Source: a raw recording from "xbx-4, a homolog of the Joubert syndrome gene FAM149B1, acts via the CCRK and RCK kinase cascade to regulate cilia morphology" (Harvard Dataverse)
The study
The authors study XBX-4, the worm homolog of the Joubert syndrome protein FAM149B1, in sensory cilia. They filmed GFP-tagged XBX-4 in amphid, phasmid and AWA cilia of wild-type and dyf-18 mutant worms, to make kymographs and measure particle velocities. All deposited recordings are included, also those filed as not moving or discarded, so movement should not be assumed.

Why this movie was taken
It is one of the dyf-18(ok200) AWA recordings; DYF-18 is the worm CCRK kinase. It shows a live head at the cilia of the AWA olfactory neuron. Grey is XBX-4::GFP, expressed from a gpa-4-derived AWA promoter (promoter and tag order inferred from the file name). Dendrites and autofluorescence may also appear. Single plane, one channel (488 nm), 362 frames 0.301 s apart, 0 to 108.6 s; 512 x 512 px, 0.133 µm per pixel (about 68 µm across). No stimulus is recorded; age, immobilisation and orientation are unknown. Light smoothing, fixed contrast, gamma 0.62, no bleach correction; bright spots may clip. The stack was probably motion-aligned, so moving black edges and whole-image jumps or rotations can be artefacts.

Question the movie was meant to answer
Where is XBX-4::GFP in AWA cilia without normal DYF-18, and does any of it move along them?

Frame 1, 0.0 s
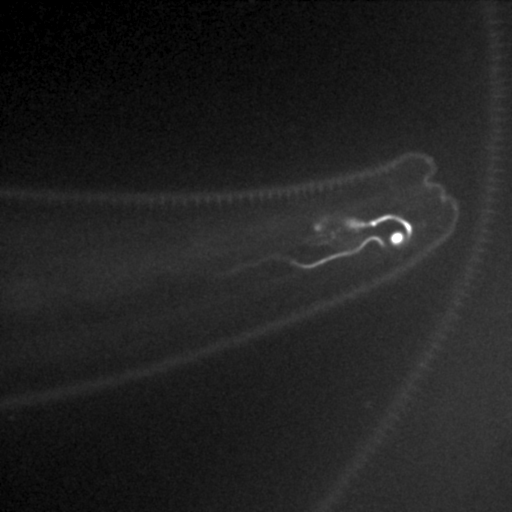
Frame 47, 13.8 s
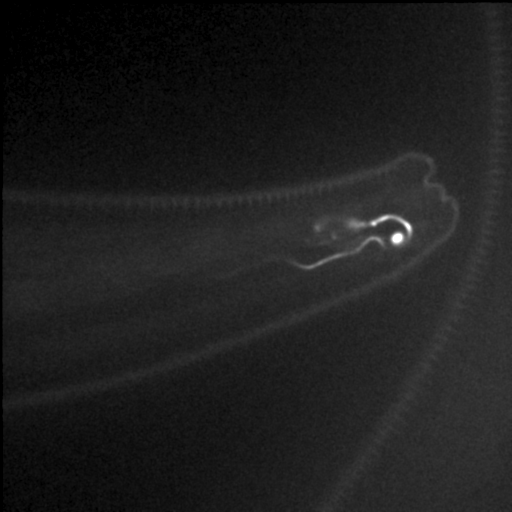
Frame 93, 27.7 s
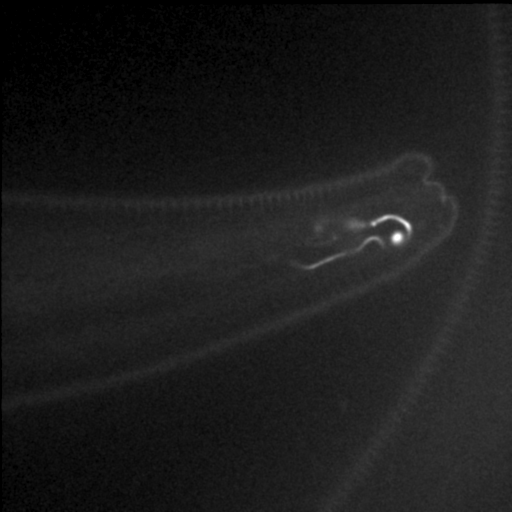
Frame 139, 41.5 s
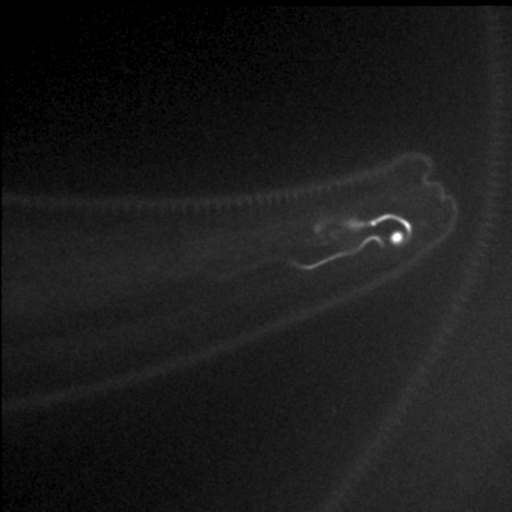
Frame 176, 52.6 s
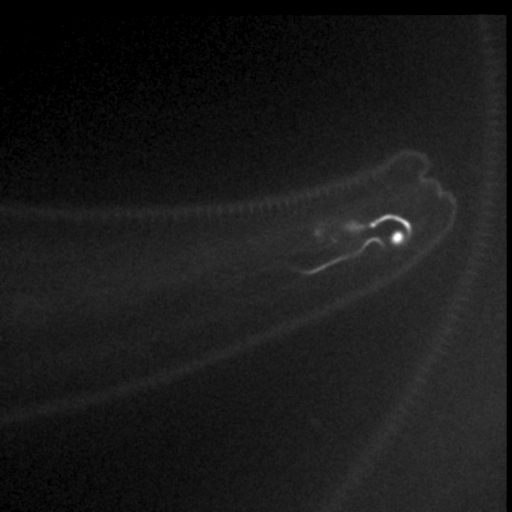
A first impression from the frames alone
XBX-4 trains move more than twice as fast in the thin process as in the hook. Seen (notes): about 0.6 to 0.7 µm/s near the spot, over 1 µm/s farther along the hook, and about 1.7 µm/s in the thin process. Known: worm anterograde IFT runs at about 0.75 µm/s with both kinesins and at about 1.3 µm/s with OSM-3 alone (PMC3112216). Inference: kinesin-II may hand over to OSM-3 along an overlong cilium. The value of 1.7 µm/s exceeds that norm, so either motor regulation differs without the CCRK kinase, or the thin process uses another motor such as dynein. Tilt of the hook out of the plane would lower its projected speed, so part of the gain could be geometric.

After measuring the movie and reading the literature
Cilium cargo speeds up along an overgrown cilium
In three of four recordings of worms lacking the kinase DYF-18, packets of the protein XBX-4 leave the base of the AWA cilium at about 0.55 to 0.7 µm/s and reach about 1.3 to 1.6 µm/s farther out; this fits a known handover from a slow to a fast motor, but no motor was imaged and wild type could not be measured.

What could not be tested comes first: no motor was imaged, the two wild-type recordings gave no measurable trains, and passage of single trains from hook to thin process was tested and not shown. The speeds are seen; their cause is inferred.

XBX-4::GFP packets do not keep one speed in this dyf-18 AWA cilium. Near the base of the hook they travel at 0.61-0.66 µm/s; in the thin process they run at 1.45-1.70 µm/s, away from the nose. Injected trains of known speed were recovered correctly on both paths. The rise appears to start inside the hook, reaching 1.10 at 5.5 µm, but in one of six time blocks (frames 1-58) the far hook stayed near 0.5. The contrast is firm; its exact position in the hook is less so.

Two of the three other dyf-18 recordings repeat it, more clearly. Their cilia also thicken at the nose and turn back as a long thin process. Speed rises from 0.50-0.59 to 1.34 µm/s in 007, and from about 0.7 to about 1.55 in 014. Of trains that passed the tracker's filter, 10 of 11 and 7 of 8 gained over 1.5-fold, but 10 of 18 peaks in 014 did not pass. The fourth, a short rod, showed only a slow forward bias.

Tilt would have to be about 66 degrees. Widths are mostly 0.5-0.7 µm in slow and fast stretches, with some local widening, so tilt can be a correction, hardly the cause. Frame averaging blurs but does not change slopes, and this movie has none stated.

The ordinary explanation is best, about 70%. In worm cilia kinesin-II starts trains and faster OSM-3 gradually replaces it; single-motor speeds are about 0.55 and 1.2 µm/s. The ratios here, 2.2-2.5, are close to that pair. The top speed in two recordings is above the published value; temperature, scale or cell type may account for it. One motor slowed proximally remains a rival.

What is left as new is a speed profile for XBX-4 in dyf-18 AWA cilia and its variable position: about 1 µm/s is reached roughly 4, 10-12 and 23 µm from the visible base in three recordings (bases and gaps inferred). Distal entry of kinesin-II without DYF-5 is reported second-hand, so this would not be surprising. Nearest paper opened: PMC11043347.

The source paper could not be opened; its record says AWA velocities were quantified. A wild-type AWA profile with KAP-1 and OSM-3 imaging would decide.

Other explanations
1. Tilt: 0.65 against 1.6 needs about 66 degrees, about 7 µm of depth over 3 µm projected (main), and about 18 µm over 8 µm in 007 (my geometry). Widths are mostly 0.5-0.7 µm in slow and fast stretches, with local widening to 0.86 (007, 8 µm), 0.83 (014) and at path ends. No z-stack, so modest tilt remains; as main cause about 4%.
2. One motor slowed proximally by crowding or microtubule state: fits the gradual rise; in 007 slow travel continues at least 8 µm past the bulb, so crowding at the bulb alone does not explain it. About 18%.
3. Another motor, such as dynein, or a separate process feeding the thin part: in 007 and 014 trains accelerate smoothly on one continuous path, and fitted reverse tracks run at about 1.3-3 µm/s among the stronger ones. In the main movie not excluded. About 6%.
4. Scale or frame-time error: cannot create the ratio; may explain part of the high top speed (with temperature or cell type).

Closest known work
Nearest: PMC11043347 (passages opened): wild-type phasmid trains accelerate as OSM-3 gradually replaces kinesin-II. Same gradual acceleration; differs in neuron, genotype, cargo and in having imaged motors. Left as new: the same kind of profile for XBX-4 in dyf-18 AWA cilia, with a variable position (3 recordings).
PMC3112216 (passages opened): 0.75-0.79 proximal, 1.19-1.30 distal; single-motor values about 0.55 and 1.2. Differs in cargo, neuron, genotype, lower top speed.
PMC5331336 (passages opened): gradual handover; retrograde about 1.7 µm/s.
PMC4171540 (passages opened): cites Burghoorn 2007 for lost motor coordination and distal kinesin-II in dyf-5; Burghoorn (PMC1855366) not openable, its cited title says motor speeds are reduced.
PMC11593760 (passages opened): in AWA, OSM-6 movement only in the primary stalk, very rarely in thin branches; no dyf-18.
PMC9391949 (opened): dyf-18 and dyf-5 loss elongates cilia; AWA lacks clear middle and distal segments. No speeds.
PMC13126320 (passages opened): xbx-4 behaviour.

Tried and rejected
Hook-to-thin train matching over the 3.6 µm gap: best of four tests p=0.01 uncorrected, at a 1.8 s lag implying 4-5 µm/s, not credible; the same test also failed across the bulb gaps of 007 (p=0.90) and 014 (p=0.17), so it lacks a positive control.
Line fit without time-reversal subtraction: dominated by focus flicker at 4-6 µm of the hook.
Thin-process bootstrap in a check: invalid (one block too short), redone in a check.
Retrograde speed after half-plane filtering: biased high, replaced by direct line search.
Wild-type sensitivity to injected 0.65 µm/s trains: recovered at 12% amplitude, at 6% in both stalks but poorly in the wt064 upper branch, hardly at 3%; main-movie fluctuations are about 5% SD, so missing trains in wild type is weak evidence. In 000, injected trains were recovered only at 12%.
Averaging: 014 and wt078 frames are means of 3 raw frames (about 0.3 s); this blurs a fast train by about 0.5 µm but does not change its slope (inference), and main and 007 carry no stated averaging. Single-plane projection is treated under tilt. Stack alignment moves the whole field and cannot give different speeds along one path (inference).
Searches found no AWA speed-by-position profile.

